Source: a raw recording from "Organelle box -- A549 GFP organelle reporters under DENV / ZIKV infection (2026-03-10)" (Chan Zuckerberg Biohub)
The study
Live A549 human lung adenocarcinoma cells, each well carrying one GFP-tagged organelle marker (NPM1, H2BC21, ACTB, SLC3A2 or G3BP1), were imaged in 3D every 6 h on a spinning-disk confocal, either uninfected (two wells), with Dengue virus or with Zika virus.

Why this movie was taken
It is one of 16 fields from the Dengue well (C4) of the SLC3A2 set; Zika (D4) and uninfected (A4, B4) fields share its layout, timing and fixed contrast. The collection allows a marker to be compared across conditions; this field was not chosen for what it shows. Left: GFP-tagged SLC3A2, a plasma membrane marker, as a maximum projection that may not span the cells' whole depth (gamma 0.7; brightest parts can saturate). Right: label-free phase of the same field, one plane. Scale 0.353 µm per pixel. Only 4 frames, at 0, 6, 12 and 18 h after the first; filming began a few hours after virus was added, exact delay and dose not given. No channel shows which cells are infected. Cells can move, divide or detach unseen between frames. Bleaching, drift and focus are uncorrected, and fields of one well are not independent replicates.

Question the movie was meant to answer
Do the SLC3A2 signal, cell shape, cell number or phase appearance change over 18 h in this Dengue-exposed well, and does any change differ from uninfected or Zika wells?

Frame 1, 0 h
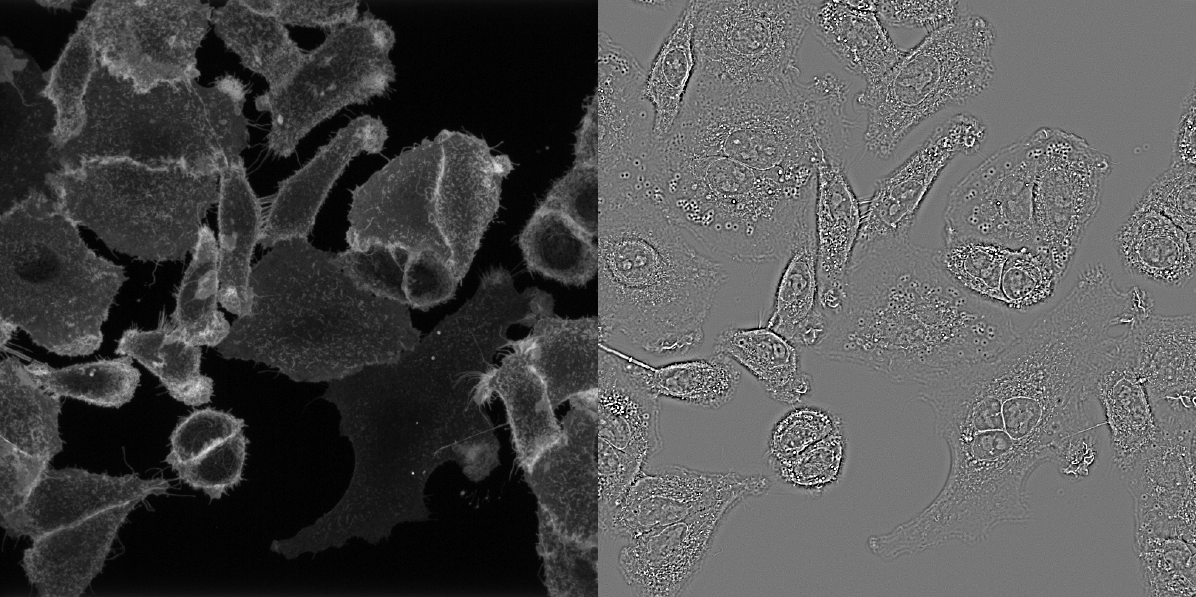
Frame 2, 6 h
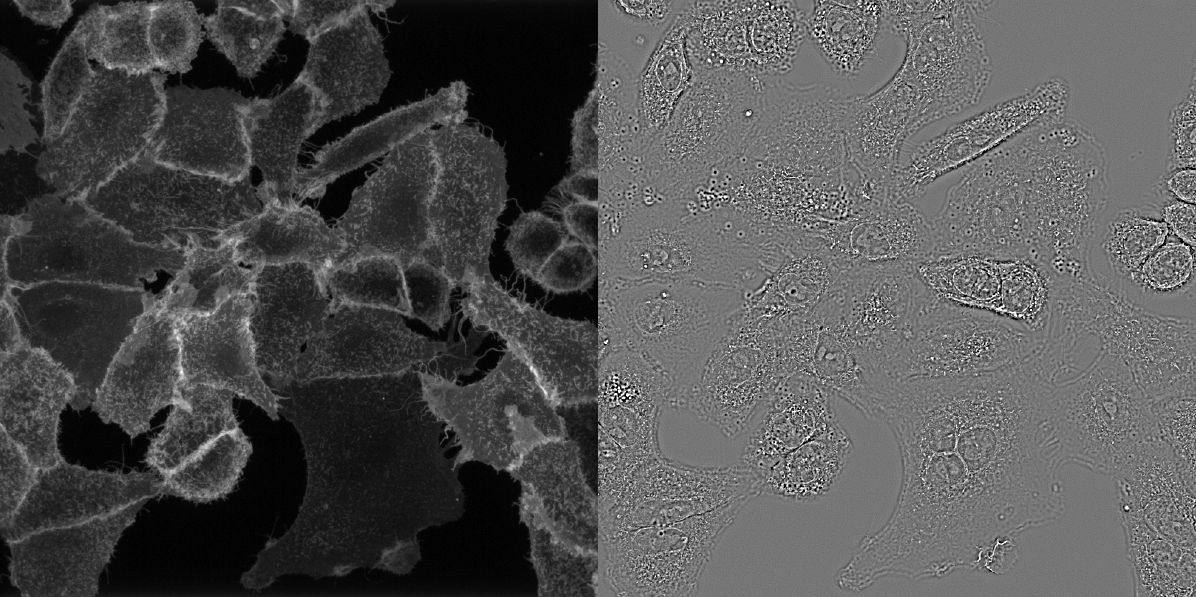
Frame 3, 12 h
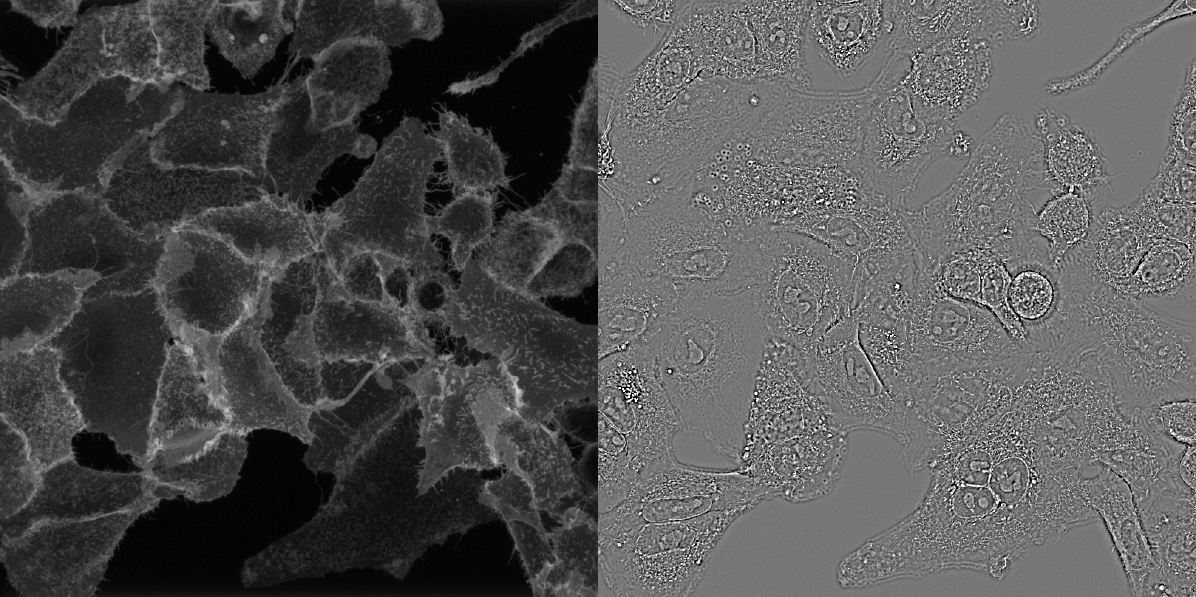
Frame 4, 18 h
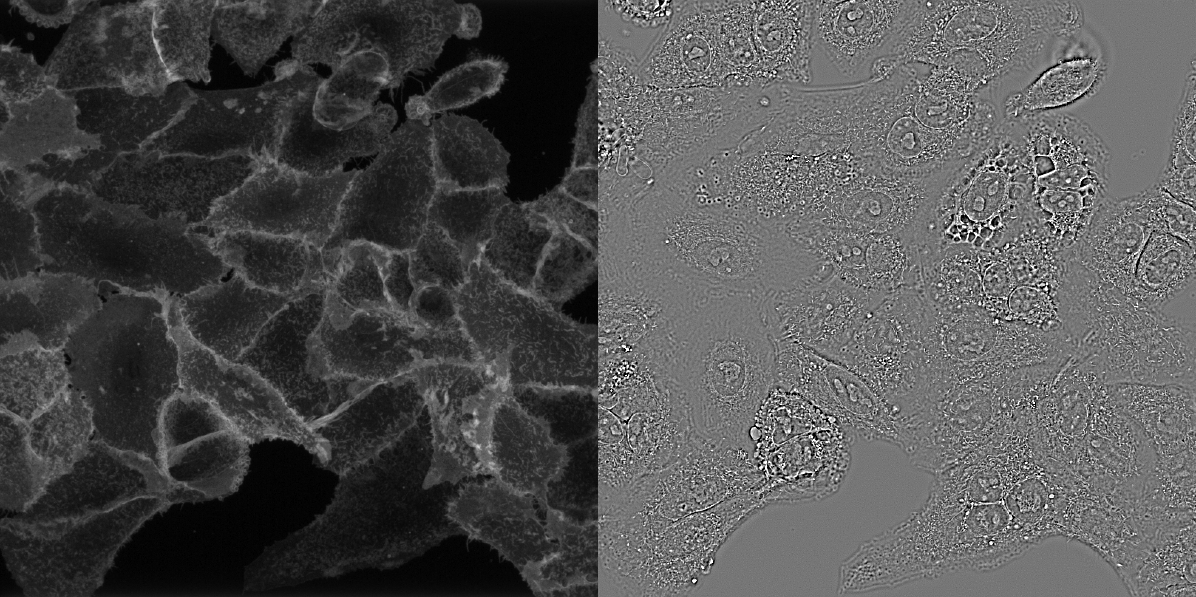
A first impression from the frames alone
Coarse, honeycomb-like phase bodies fill three touching cells within one 6 h interval. At 18 h, sharply edged bodies crowd around nuclei that still look intact. At 12 h the same cells lacked them. The SLC3A2 outlines stay flat and continuous, so the change is internal and precedes any rounding or loss of attachment. No obvious SLC3A2 rings match the bodies, which mildly favours ER-derived vacuoles or droplets over vacuoles made from plasma membrane, but a maximum projection could hide rings. Flavivirus-induced ER vacuolation is plausible (inference). Osmotic, lysosomal or lipid responses are also possible. According to the notes, the uninfected fields examined lack this.

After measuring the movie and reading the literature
Fluid-like vacuoles appear late in virus-exposed cells
Between 12 and 18 hours of filming, three touching lung cells in a Dengue-exposed well filled with clear, sharply walled bubbles around intact-looking nuclei while staying flat; bubbles of a similar kind were seen by eye at 18 hours in all 4 virus-well fields viewed and in neither of 2 uninfected fields, too few to prove that the virus causes them.

What the claim of a Dengue effect needs is missing: an infection marker, ER or lysosome markers, other focal planes, and blind scores of all 63 fields. The change itself is seen; its cause and membrane are not tested.

Three of three touching, flat A549 cells change between 12 and 18 h. At 18 h their perinuclear cytoplasm is packed with polygonal, thin-walled bodies around nuclei whose outlines and nucleoli remain crisp. Nine cleanly closed ones measure 1.7-4.8 um. At 12 h the same cells show none in the plane given. Coarse phase contrast there doubles while a control region is level, so a field-wide focus or display change did not make this. The phase panel is one plane of a computed reconstruction: a slice shift in these cells alone, or reconstruction sharpening of the walls, remains possible, though packed bodies of this size should leave some defocused trace at 12 h.

Lumens are dark where nucleoli and granules are bright, which suggests watery contents and disfavours lipid droplets. The history is partly traceable: two flat neighbours at 0-6 h, then the right one replaced by a bridged pair at 12 h, then all three vacuolated. Division is inferred.

SLC3A2 shows continuous outlines and no rings. A slight wall excess exists, but 40-50% of ordinary tiles match it. A maximum projection can hide faint rings, so a surface origin is not excluded.

By eye, similar bodies occur at 18 h in 4 of 4 infected-well fields, including this one, and in 0 of 2 uninfected fields. That is suggestive only: 1 in 15 by chance even if fields were independent, with one well per virus, unblinded, and mostly denser infected fields. The counters do not support every field: DENV_0 does not rise, and closed bodies in ZIKV_15 are 5 at both 12 and 18 h. Isolated vacuoles are present at 0 h in ZIKV_13 and 12 h in ZIKV_15. So 'late only' holds for this cluster, not for every vacuole.

The best explanation is virus-associated vacuolation (about 60%), perhaps swollen ER (about 45%); macropinocytic or endolysosomal vacuoles are the main rival. The nearest paper opened, PMC6971992, describes ER-derived vacuoles with Zika; PMC8121593 reports vacuolated monocytes with Dengue. What is left as new is the Dengue/A549 setting and one three-cell cluster whose timing coincides with a recent division. Monel et al., the key Zika study, could not be opened. Next: blind scoring of all fields, then ER, LAMP1 and viral antigen staining of the same cells.

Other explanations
Origin of the bodies (share of probability). Macropinosome or endolysosomal vacuoles: 30%. Phase-lucent vacuoles fit; such vacuoles are induced in A549 by a drug (PMC9267113, abstract only). Absent SLC3A2 rings are only mildly against, since the protein can be sorted away and the projection hides faint rings. Fluid pockets under or between cells: 10%; some ZIKV_15 bodies abut cell borders and ZIKV_13 lobes lie by bright SLC3A2, but the main-movie bodies wrap nuclei. Local slice change revealing bodies already present: 10%; a field-wide change is excluded by the control region, a shift in these cells alone is not, as only one plane is available. Lipid droplets: under 5%; they should be bright like nucleoli and granules, whereas these lumens are dark.
Cause. Crowding, osmotic, well-position or other stress unrelated to virus: about 40%. It predicts such cells in some of the 29 uninfected fields not opened; sparse ZIKV_13 argues against crowding alone, with one clear cell.

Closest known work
Nearest opened: PMC6971992 (passages), a review describing extensive ER-derived vacuoles and paraptosis-like death in Zika-infected cells, citing Monel et al. 2017. Same: large cytoplasmic vacuoles in flavivirus-exposed cells. Differs: Zika, ER origin shown there; here Dengue well, A549, label-free, origin unknown. Left as new: only the Dengue/A549 setting and the appearance within one 6 h interval in a division pair plus neighbour (1 cluster). Nearest for Dengue, opened: PMC8121593 (passages), vacuolated monocytes after Dengue coculture at 24 h, 82.5% against 24.1% mock, linked to TNF-alpha; different cells, and mock was not zero. PMC7508361 (passages): Zika, human myoblasts, EM at 48 h. PMC9555206 (passages): 217 of 247 Zika-infected neural progenitors vacuole-positive. Monel et al. (PMC5470047): tried, not in the open collection. PMC13288479 (keyword search only): Zika/West Nile in A549, no match for vacuoles. Abstract only: PMC6249643 (label-free holotomography of other viruses), PMC9267113.

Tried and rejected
Enclosed-loop detector: found nothing, including visible positives; discarded. Blob and closed-body counts: find the main cluster, miss DENV_0; used only within this movie. SLC3A2 wall enrichment: above its shifted null, rejected as non-specific after testing ordinary tiles. Lipid droplets: disfavoured by phase polarity. Lower-left pair of this movie at 18 h: mottled, blebbing, rounder; not counted as the same state. Not run: blind scoring of all fields, z-planes, marker staining.

